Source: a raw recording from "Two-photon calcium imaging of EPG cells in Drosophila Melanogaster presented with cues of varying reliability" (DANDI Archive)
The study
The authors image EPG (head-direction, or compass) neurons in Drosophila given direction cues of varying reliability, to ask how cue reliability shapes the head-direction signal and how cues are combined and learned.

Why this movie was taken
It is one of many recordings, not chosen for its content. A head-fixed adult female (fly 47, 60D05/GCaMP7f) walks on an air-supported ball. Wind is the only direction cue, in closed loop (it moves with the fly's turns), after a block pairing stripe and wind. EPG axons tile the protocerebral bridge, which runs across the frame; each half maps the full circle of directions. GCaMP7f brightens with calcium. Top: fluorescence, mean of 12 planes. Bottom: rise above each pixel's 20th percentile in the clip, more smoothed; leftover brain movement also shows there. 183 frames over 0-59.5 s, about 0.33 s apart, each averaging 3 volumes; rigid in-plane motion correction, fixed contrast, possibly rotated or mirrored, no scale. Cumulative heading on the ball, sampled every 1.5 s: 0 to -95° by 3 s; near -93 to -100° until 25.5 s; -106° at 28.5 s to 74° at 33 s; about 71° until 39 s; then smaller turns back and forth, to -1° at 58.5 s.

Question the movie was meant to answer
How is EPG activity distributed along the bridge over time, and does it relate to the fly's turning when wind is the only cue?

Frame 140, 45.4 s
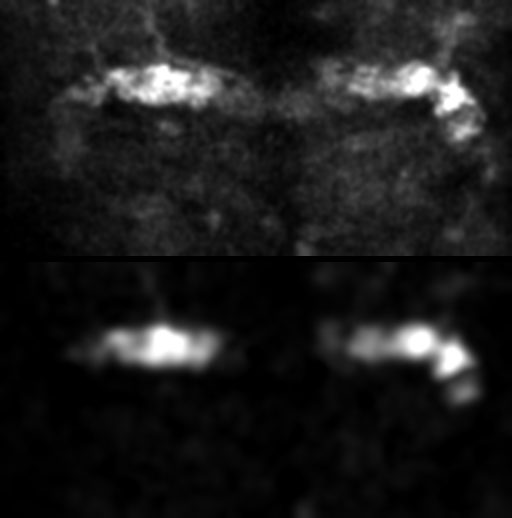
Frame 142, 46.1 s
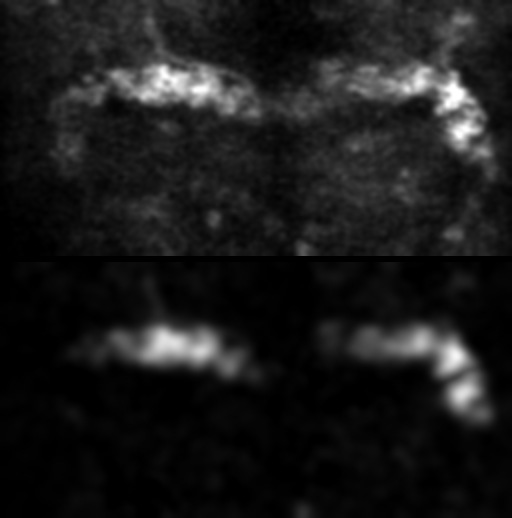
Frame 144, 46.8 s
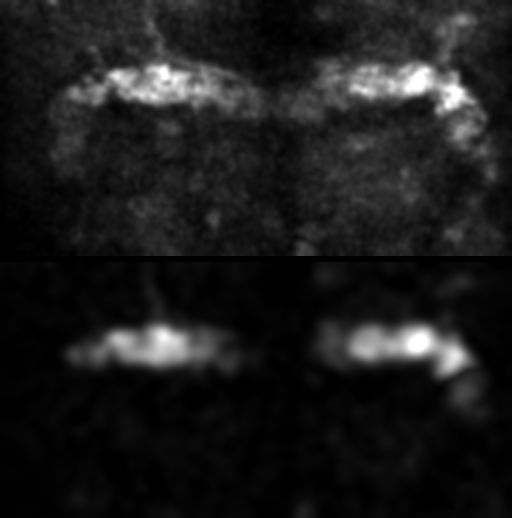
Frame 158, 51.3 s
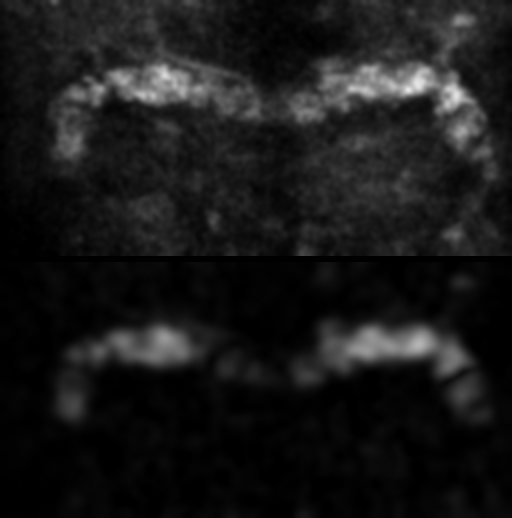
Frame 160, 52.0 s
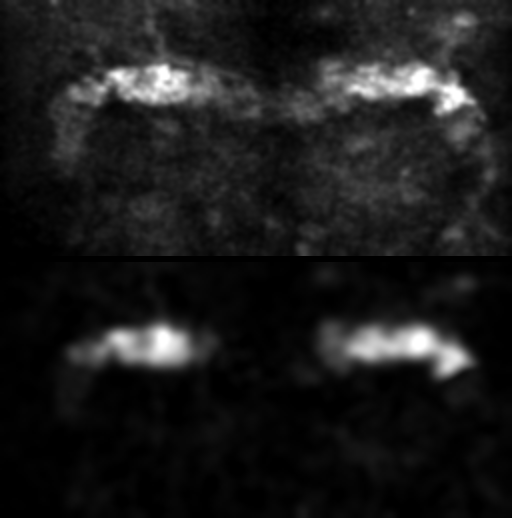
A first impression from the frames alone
The bump spreads over almost the whole ring and refocuses where it was. Seen: at 51.3 s the peaks fall while the lateral-end glomerulus of one half, the midline glomerulus of the other and the outer axons are all active, so both flanks of the bump are lit together. Total signal falls only slightly. By 52.0 s a sharp bump is back at its former place although sampled heading has changed by about 40°. Known: ring-attractor models rely on inhibition to keep a single narrow bump. Inference: inhibition weakened briefly, or wind and self-motion inputs conflicted. A fast out-and-back movement averaged over three volumes is also possible, but the faster shift at 31.7 s did not scatter the bump.

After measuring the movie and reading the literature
Compass signal briefly lights nearly the whole ring
In one frame of about a third of a second the fly's compass signal lit almost its whole brain map and then narrowed again; a simple turn blurred by slow imaging does not reproduce it, but these averaged frames cannot say whether the signal truly spread or swung extremely fast.

The test that would decide this, single volumes with full-rate yaw, could not be run, and a check made after my first draft went against that draft. I had favoured an ordinary turn blurred by averaging. That is no longer supported.

EPG compass neurons normally carry one bump of activity, repeated in each half of the protocerebral bridge. In one frame, 51.3 s, the left-end and right-midline bins rise 12-27 steady-state SDs, the right-lateral bins stay lit and the centre falls. This is the broadest of 183 frames. Background tissue does not move or defocus. The bump had been wide for about 1.3 s, and its centroid moves one way through the event while sampled heading turns +40 degrees in the matching direction.

Could averaging produce it? Not from the measured move: a narrow bump going 235 to 172 degrees, averaged over three volumes with indicator decay, gives a floor-to-top ratio of 0.13, against 0.60 observed on the same scale; moderate overshoots reach 0.21. A bump plus a uniform floor fits well (rmse 0.04 against 0.18 without the floor). But a narrow bump free to move at 800-1000 degrees per second also fits, by jumping back and forth by about 100 degrees or more, or by a full lap that cumulative heading does not show. The fit accepts a synthetic broad event too, so averaging of the raw data remains a possible source.

Counts are mixed. Of 27 bump steps above 45 degrees per frame in six movies, 9 reach ratio 0.3: 6 of 9 in one other fly, where spread follows bump speed (r = 0.72), 1 of 4 here, 0 of 2 in the same fly under the stripe, 0 of 6 in a third fly, and 2 of 6 in two dim movies. Other fast moves in this fly never did it (0 of 5), which argues against simple blur; the fly with 6 of 9 argues that speed matters.

I put true brief spread at 45%, a very fast swing at 40% and a two-site handover at 12%. Weakened inhibition and cue conflict are untested. The source paper measures width per block or over 60 s, and the passages read report no such event. The nearest work opened is a model in which bump excursions broaden the time average (PMC13450861); EPG width is reported flat across turning speed (PMC5440168). What is new is one event awaiting single-volume data.

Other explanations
1. Very fast swing of a narrow bump, blurred by three-volume averaging and indicator decay: about 40%. For: with position and amplitude free, f158 fits at 800-1000 deg/s (rmse 0.04-0.06); sampled heading rises -8 to +32 deg from 51.0 to 52.5 s, in the direction the centroid moves; in rec_15981939 broad frames accompany visible bump moves, including an out-and-back swing at f132-138. Against: it needs either back-and-forth jumps of about 100 deg or more inside 0.3 s, or a full lap (net about 350 deg) that the sampled cumulative heading does not show; capped at 400 deg/s it fails (rmse 0.14-0.17), and at 600 it is worse than bump plus floor (0.07-0.10). The cap of 400 also fails for rec_15981939's turning frames, so this failure is not specific to f158.
2. Handover between two sites without travel: about 12%; not separable at this rate.
3. Ordinary short turn blurred in time: about 1%, contradicted by a check under fixed bump shape and amplitude.
4. Motion, focus or display artefact: about 2%.

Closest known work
Nearest: PMC13450861 (passages opened), a model in which larger bump excursions broaden activity averaged over 10-100 ms while the instantaneous shape stays stable; theory, no such observed event.
PMC12321575 (passages opened): same data; width depends on cue informativeness over long windows; no single events.
PMC5440168 (passages opened): E-PG half-width flat across turning speed while amplitude varies; averages, not single events.
PMC10353971 (passages opened): ring-neuron and Delta7 inhibition models; width depends on the inhibition source; relevant to cause only.
PMC10060160: search abstract only.
Left as new: a single sub-second near-whole-bridge event, if single volumes confirm simultaneity.

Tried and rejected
- Earlier conclusion that a turn-linked swing is ordinary blur, and that broad frames recur 'whenever' the bump moves fast: withdrawn. Only 9 of 27 fast steps reach ratio 0.3.
- Speed-capped and free narrow-bump fits: cannot separate very fast swing from spread, since a synthetic broad event fits too.
- Participation ratio: also raised by two-flank resting states and noise.
- Brain movement: none found.
- Not run: single volumes, full-rate yaw, inhibition, cue conflict.
- Limits: hand-drawn bridge masks; templates from two clips of one fly with uneven phase coverage; phase steps are themselves uncertain in broad frames.

